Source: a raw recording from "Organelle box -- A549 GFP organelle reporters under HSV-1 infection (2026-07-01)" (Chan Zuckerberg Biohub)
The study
Live A549 human lung adenocarcinoma cells, each well carrying one GFP-tagged organelle marker, are left uninfected or infected with mCherry-tagged herpes simplex virus 1 (HSV-1) at MOI 3 and imaged on a spinning-disk confocal.

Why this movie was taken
It is one of 16 infected fields (well B2) filmed with GFP-tagged H2BC21, a chromatin marker; 9 uninfected fields (well A2) are the control. It was not chosen for what it shows, and fields of one well may overlap. Top left: H2BC21-GFP, maximum projection that may not span the whole cell depth. Top right: label-free phase reconstructed from brightfield, one plane. Bottom left: the virus's mCherry, which reports infected cells, one plane. Bottom right: Hoechst (DNA), one plane. There are only 7 frames, at 0, 3, 6, 9, 12, 15 and 18 h after virus was added; cells can move, divide or detach unseen between them. Scale 0.351 µm per pixel. Fluorescence is reduced in size and shown at fixed contrast with gamma 0.7; the brightest parts can saturate. Bleaching, drift and focus are uncorrected.

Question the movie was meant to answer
Do chromatin distribution, nuclear and cell shape, and viral mCherry signal change over 18 h after virus is added, and if so when and in which cells?

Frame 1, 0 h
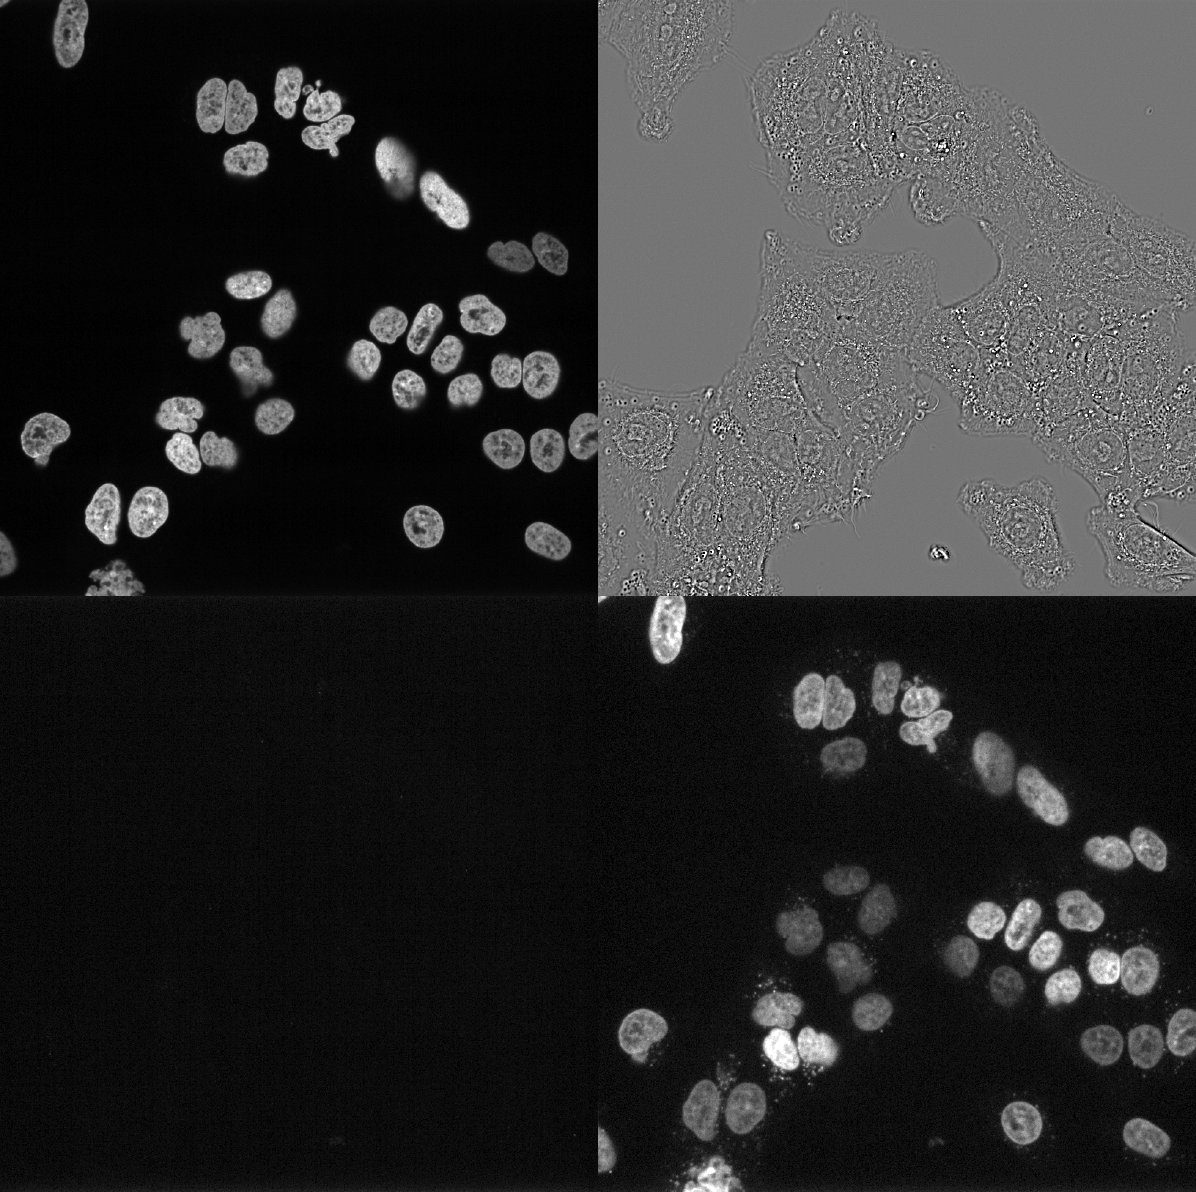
These A549 lung carcinoma cells are at their pre-infection baseline: flat, spread and joined into islands, with free lamellar edges facing bare substrate. H2BC21-GFP is a core histone built into nucleosomes, so it maps the host chromatin, while Hoechst binds DNA of any origin. Nearly every nucleus is in interphase, with finely mottled chromatin around dark gaps that are probably mostly nucleoli, and no clear mitotic figures. H2B and Hoechst brightness differ independently between nuclei, which probably reflects reporter expression, dye uptake, DNA content and focal height. Some nuclei are already lobed, two neighbours in the upper island carry small buds or micronuclei, and one at the lower edge is a cluster of clumps. These irregularities, common in aneuploid cancer lines, cannot be blamed on the virus.

From other work, HSV-1 capsids dock at nuclear pores and release DNA into the nucleus, where transcription and replication build compartments that exclude host chromatin and push it toward the envelope. The experiment asks when that happens here, and in which cells. No cell shows mCherry above background, as expected before viral genes are expressed, so this panel cannot yet tell which cells have taken up virus. At MOI 3, random uptake would leave about 5% without an infectious particle.

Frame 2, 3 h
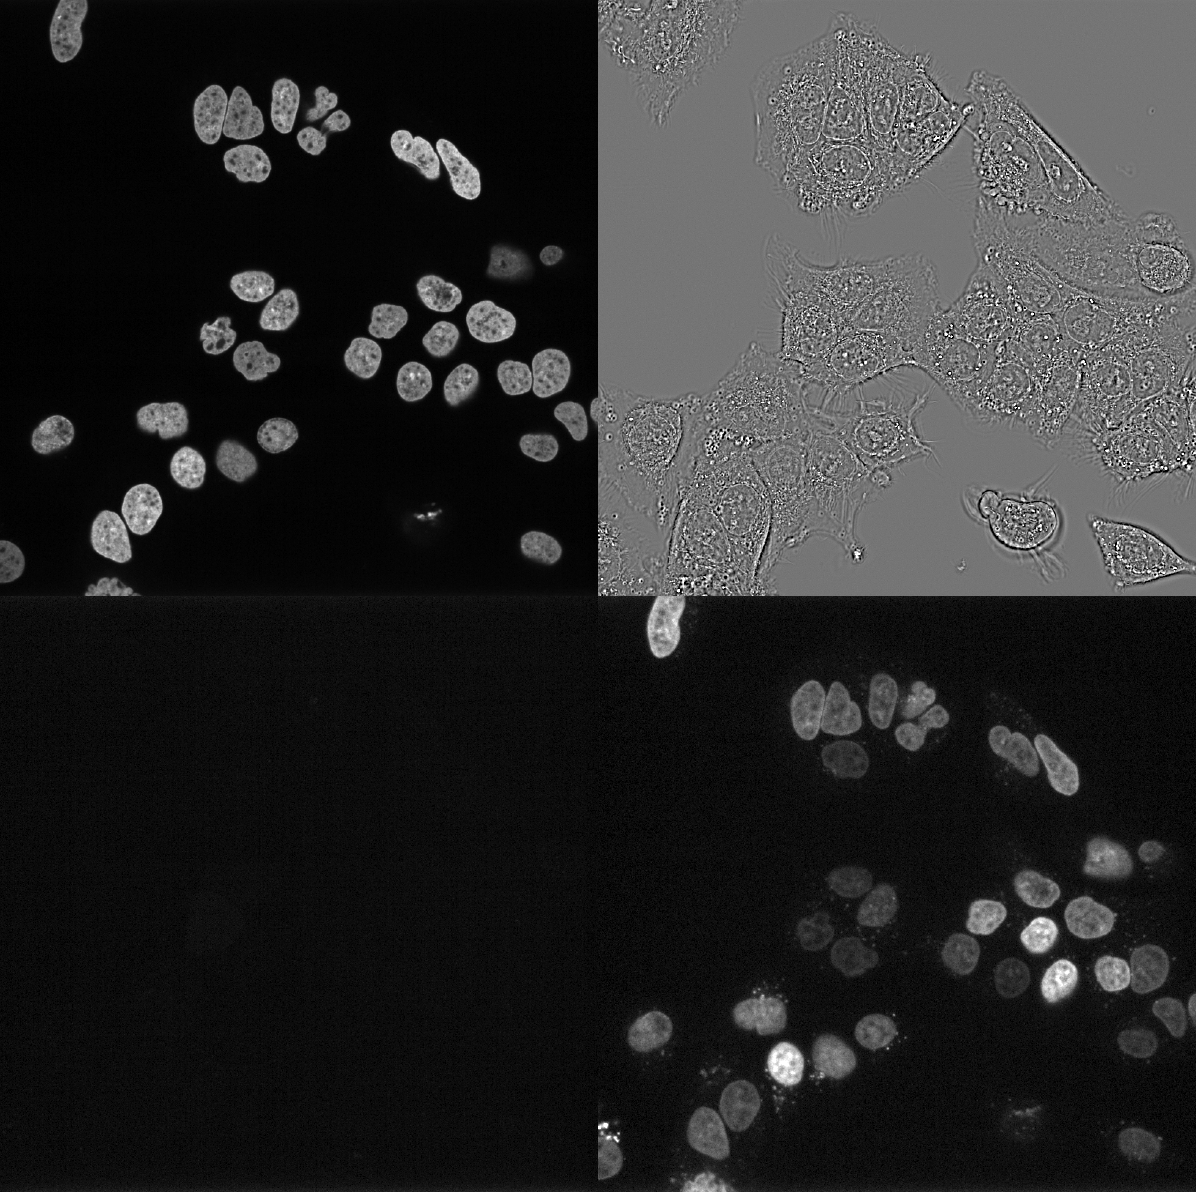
The cells are pulling in their margins, their chromatin is reorganizing, and one cell has probably begun viral expression. Many nuclei trade large irregular gaps for more numerous small, round holes in H2BC21, in most cells at once. The same change appears in other infected fields but not in uninfected ones over these 3 h, so it probably belongs to infection; nucleoli that round up or split could make such holes, as could early viral compartments, and without a viral or nucleolar marker the two cannot be told apart. The lobed nucleus in the middle island goes further, shrinking around large voids. A faint but cell-shaped mCherry signal surrounds it, about 1.5 times background and above anything in uninfected cells.

The upper island has parted from the neighbouring elongated pair, leaving fine, probably retraction, fibres; uninfected cells keep spreading instead, so weakened adhesion is likelier than ordinary motility. The isolated cell near the lower edge has rounded, its chromatin a narrow, broken bar in both H2BC21 and Hoechst: probably a metaphase plate seen edge-on, so rounding there need not be viral damage. Another cell in the right island has rounded around a small, compact nucleus, cause unclear.

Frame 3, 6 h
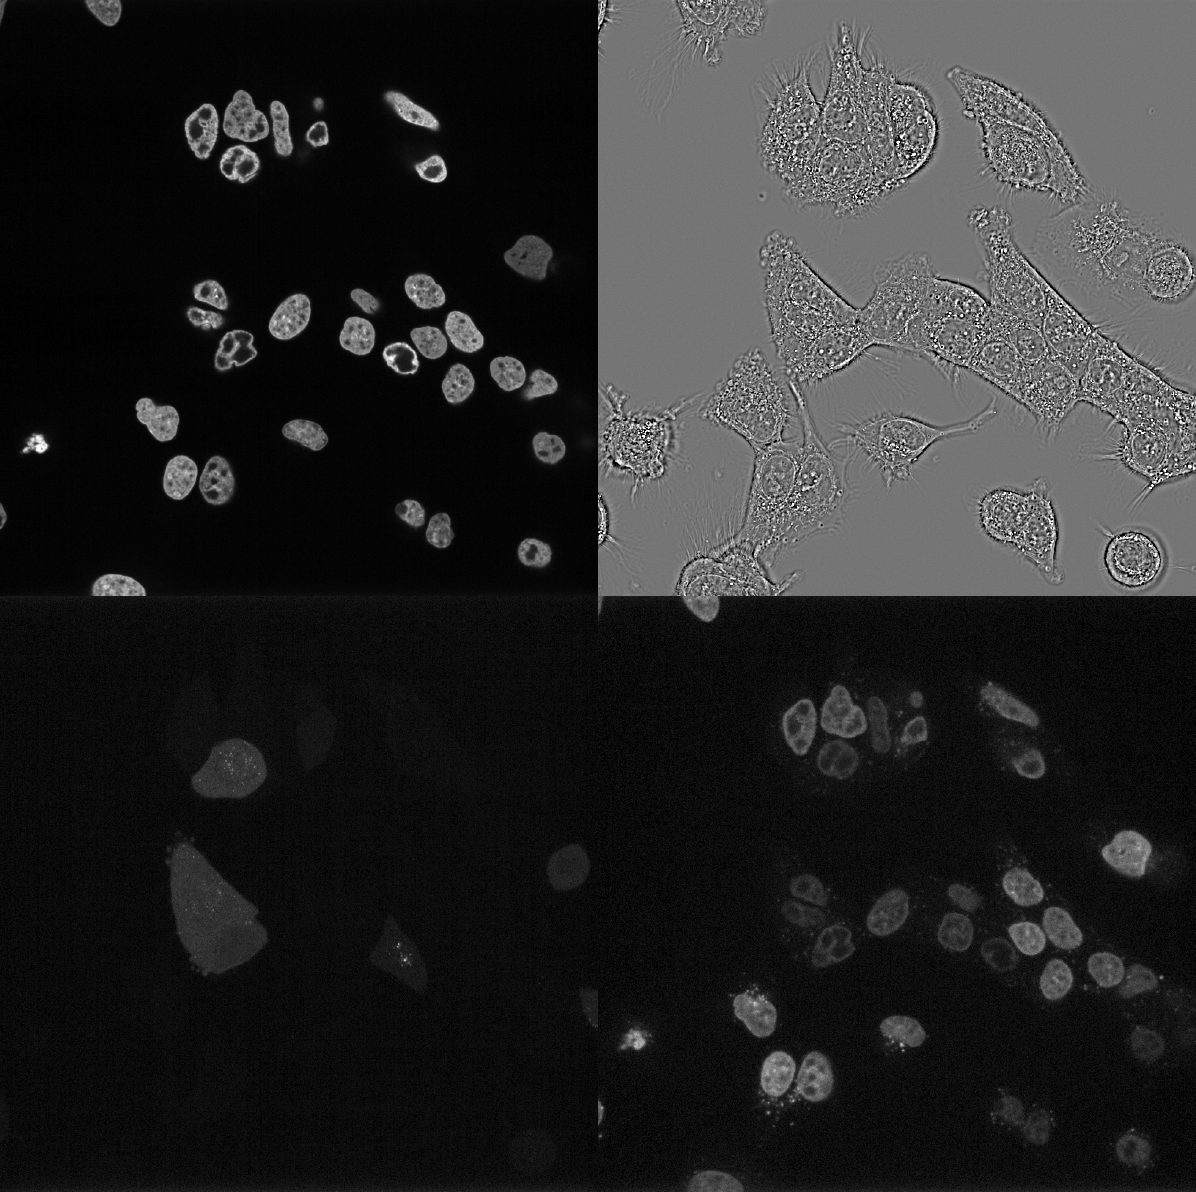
Infection has now become visible as viral expression in a subset of cells, and their nuclei are being remodelled. mCherry fills the lower cell of the upper island, the triangular middle group, one right-island cell and two rounded cells toward the right edge; other upper-island cells are faintly positive. Many of the positive cells have H2BC21 pushed into rims and strands around large voids, most strikingly the right-island cell. Hoechst is also low in the voids, so they lack dense host chromatin; they are probably expanding replication compartments, though no viral marker confirms this. Similar nuclei in cells with little mCherry suggest that chromatin displacement can precede strong reporter signal. Many neighbours stay mottled, so progression is asynchronous.

The middle group's mCherry, centred on one nucleus at 3 h, now surrounds three and is only about 20% dimmer around the lowest. Fusion would spread it this way; similarly timed separate infections remain possible.

Margins retract further, leaving many fibres, and nuclear outlines shrink by about a fifth; uninfected fields show neither. One of the rounded, mCherry-positive cells was still spread at 3 h. The presumed metaphase cell has given way to two small nuclei, supporting division. A left-edge cell has rounded around bright chromatin clumps, either mitotic or dying.

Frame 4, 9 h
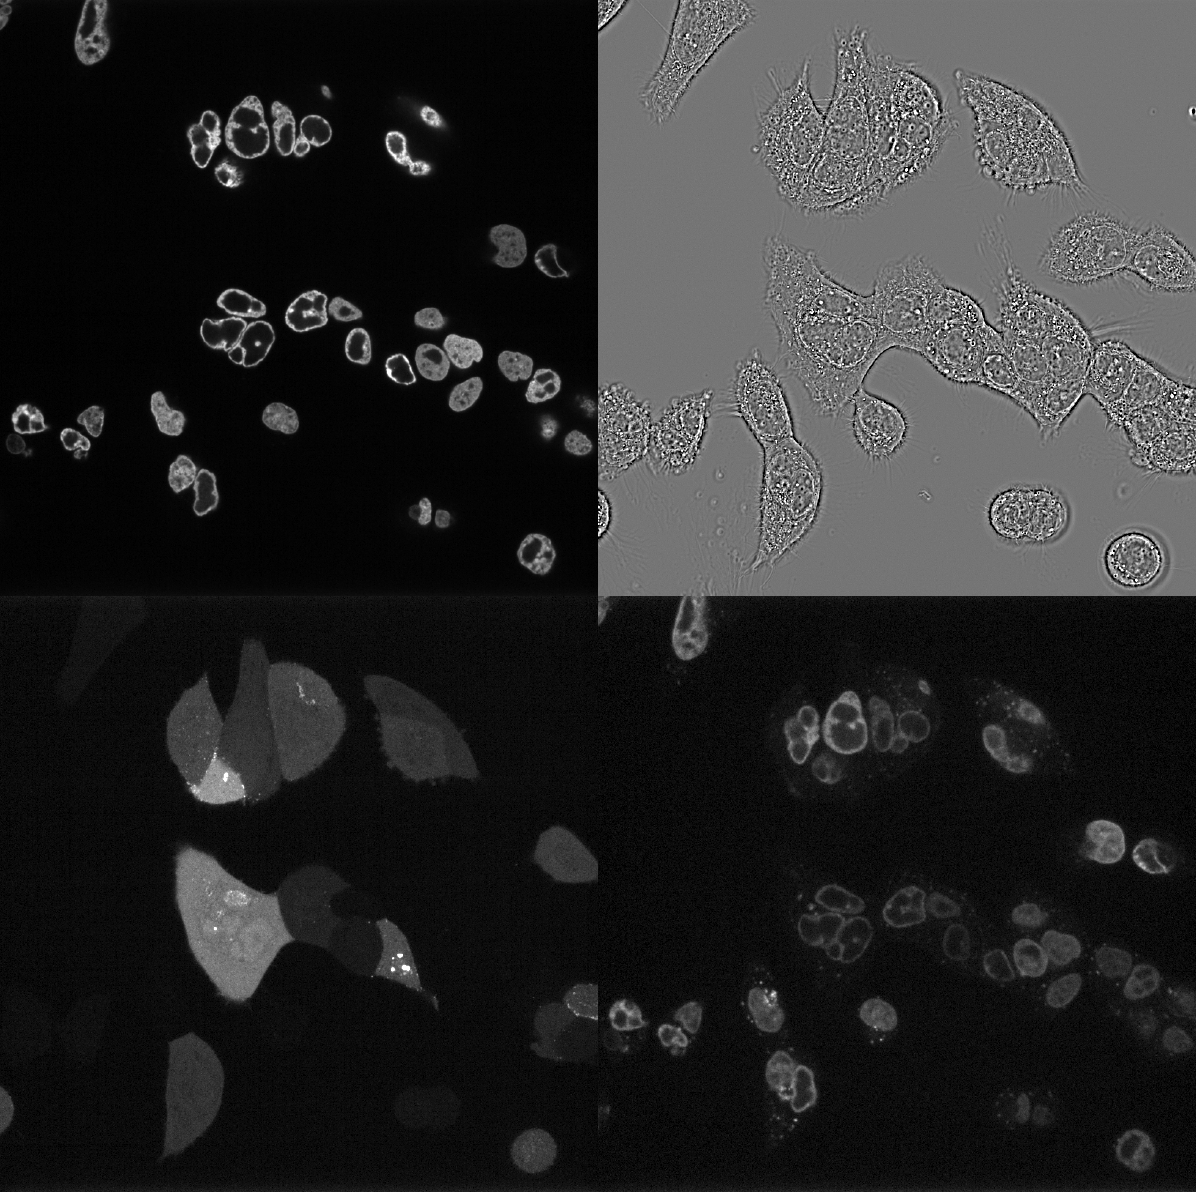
Infection has gone from a few cells to much of the field, and in the most advanced cells host chromatin is pressed against the nuclear envelope. All the upper-island cells and the pair beside them carry mCherry, and the middle group and first right-island cell have brightened strongly. In the upper and middle groups, H2BC21 voids have merged into large cavities inside thin rims. The large upper nucleus and the middle group's nuclei have swollen, as expected if replication compartments enlarge and fuse, although most nuclei in the field have smaller outlines than at the start, probably because their cells are rounding.

In the upper island, mCherry that surrounded only the right-hand nuclei at 6 h now fills the neighbouring cell equally, and the border between them is gone: probable fusion. The middle group's mCherry is even, with sharp outer borders, and strongest over the uppermost nucleus.

Chromatin and reporter match only loosely. Two dim cells linking the middle and right islands have rimmed nuclei and the dark cell between them stays mottled, but left-edge nuclei are rimmed with mCherry barely above background.

The formerly elongated lower cell has rounded with similarly marginal mCherry, so shape is an imperfect infection marker. Two cells with irregular nuclei now occupy the left-edge site, favouring division over death.

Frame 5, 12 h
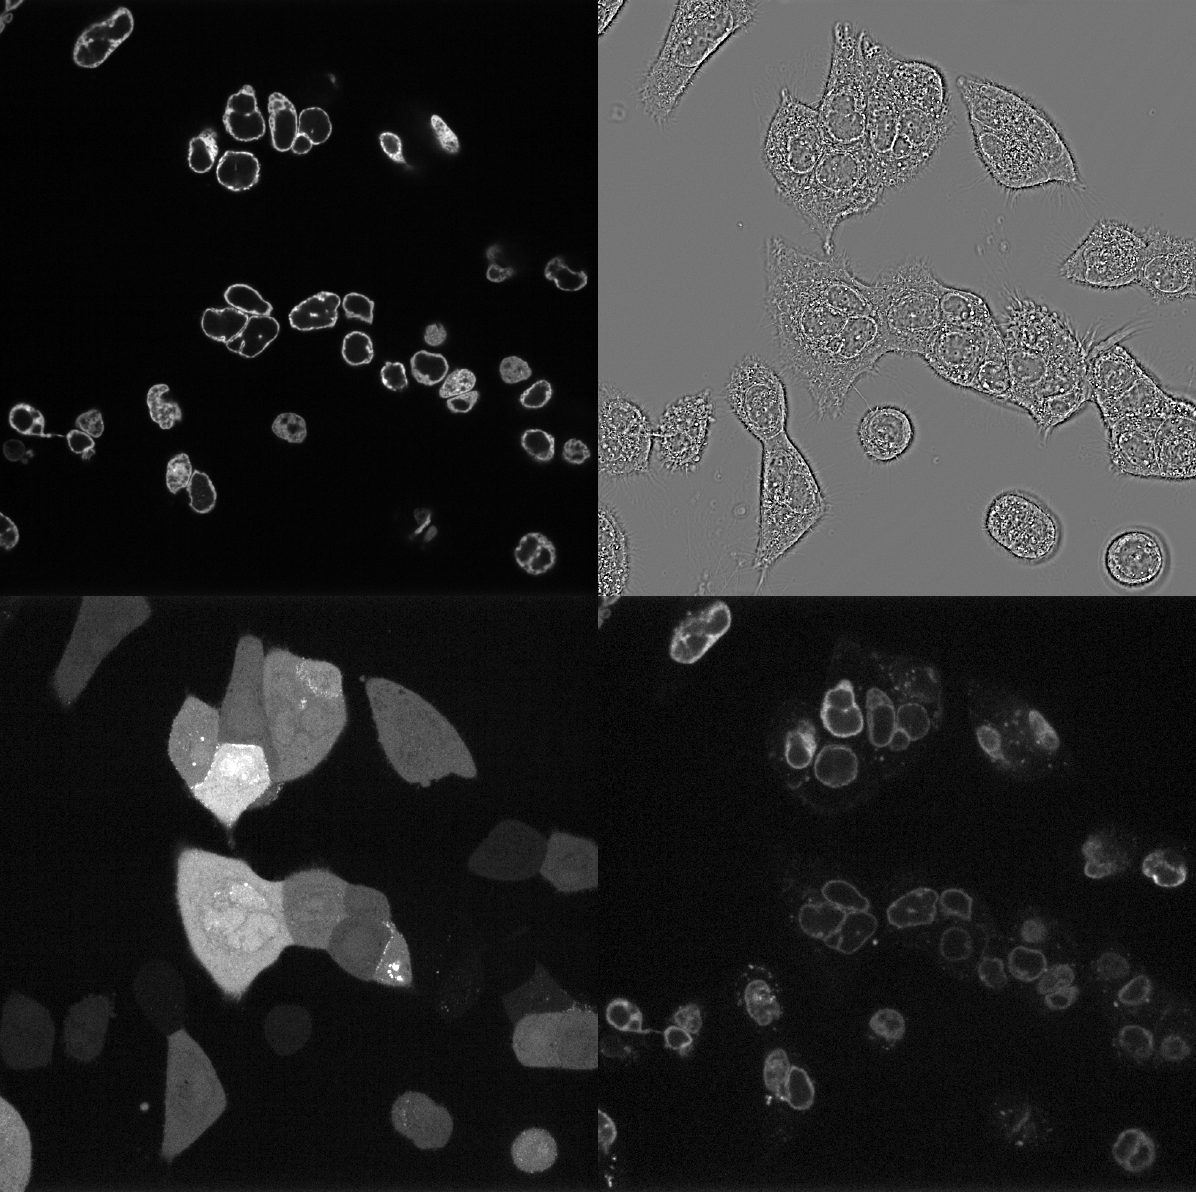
Nearly the whole field is now infected, with late-starting cells repeating the earlier chromatin changes. The dark, mottled cell linking the middle and right islands now carries mCherry, and its H2BC21 has become a thin rim. Rimmed nuclei in right-island neighbours with almost no mCherry again suggest that displacement can precede strong reporter signal. In the brightest upper-island cell, the compact nucleus has become a large, round cavity, probably a merged replication compartment. mCherry is enriched over this nucleus and those of the middle group.

mCherry puncta line contacts of the brightest upper cell and a bright right-island cell. From other work, HSV-1 spreads across junctions, but these could be particles, viral proteins or vesicles. The two halves of the elongated pair now match in mCherry, through fusion or one catching up.

A chromatin strand joins the left-edge nuclei, probably a bridge from faulty division. The rounded lower cell is now clearly, though weakly, mCherry-positive, so its rounding came before strong reporter signal.

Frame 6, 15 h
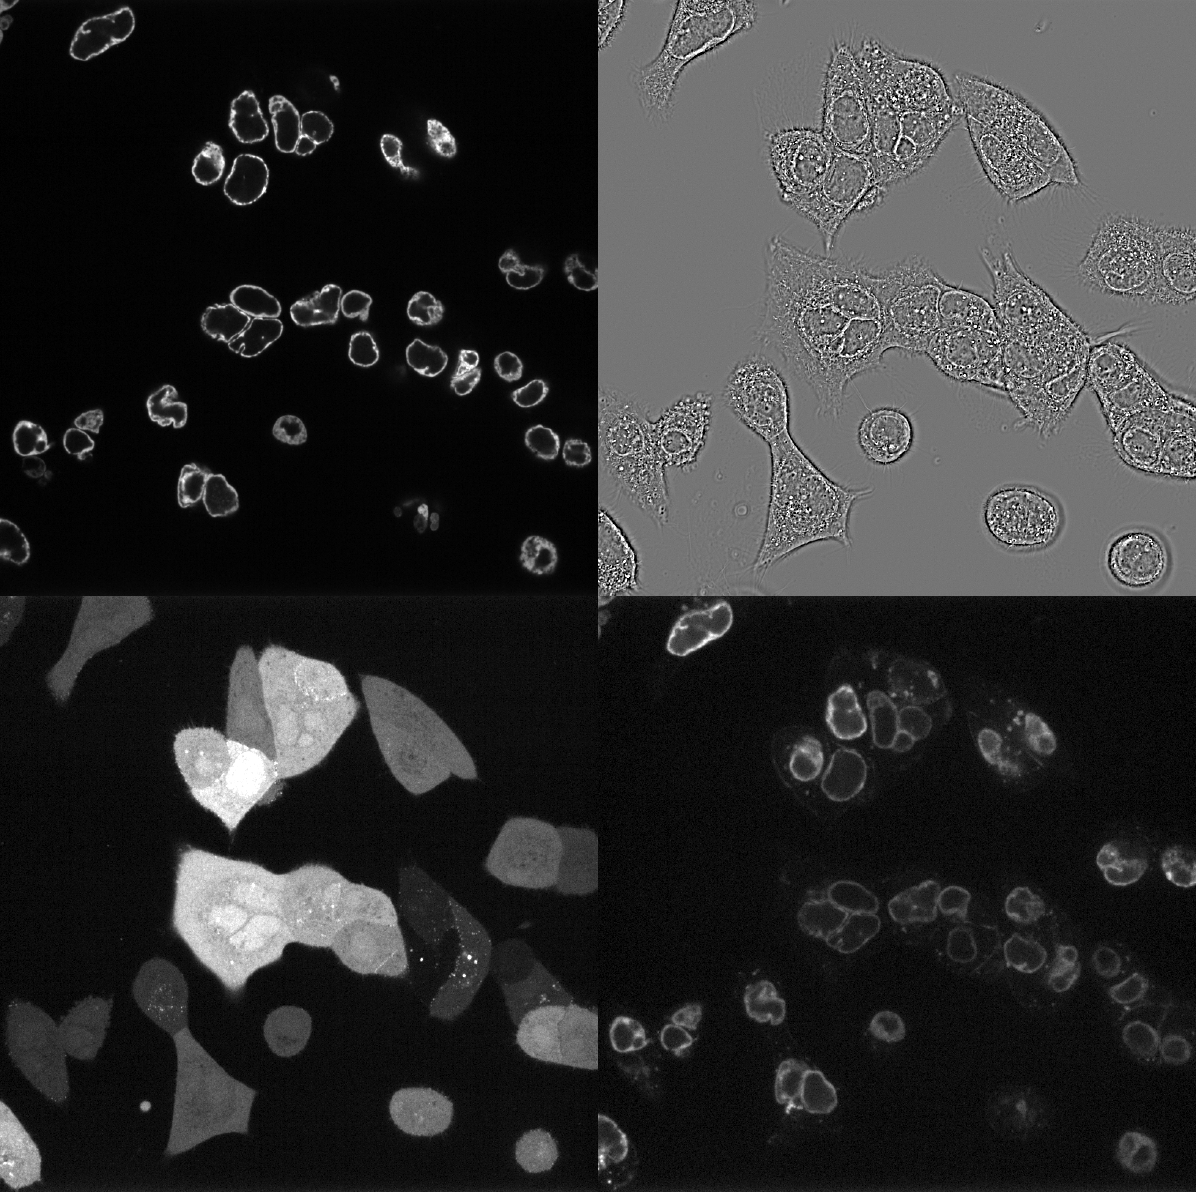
Infection is now driving viral expression or reporter accumulation in nearly every cell, and the remaining mottled chromatin is disappearing. In the right island, two nuclei that were mottled at 12 h now have H2BC21 rims around cleared interiors, and in the lower elongated pair the mottled nucleus has hollowed toward its neighbour's state. One fully rimmed nucleus there lies in a cell with only weak mCherry, far below its neighbours, so chromatin displacement can run well ahead of the reporter.

mCherry is increasingly concentrated in the large cavities: the brightest upper cell's nucleus saturates, and nuclei of the middle group and the large upper cell stand out. This could be a virus-linked protein collecting there, or free mCherry.

Between the middle group and its upper neighbours, the sharp mCherry step has softened into a gradient, and those two neighbours now match each other, suggesting fusion, though converging expression is possible. The lower neighbour and the dimmer upper cell keep sharp borders.

The small punctate cell beside the group persists as a shrunken, sharply bounded wedge, but its rimmed nucleus has left the H2BC21 image except for a faint blur: probably dying or being extruded, or lifted out of focus.

The left-edge bridge is no longer visible, either broken or out of focus. Most infected cells remain attached.

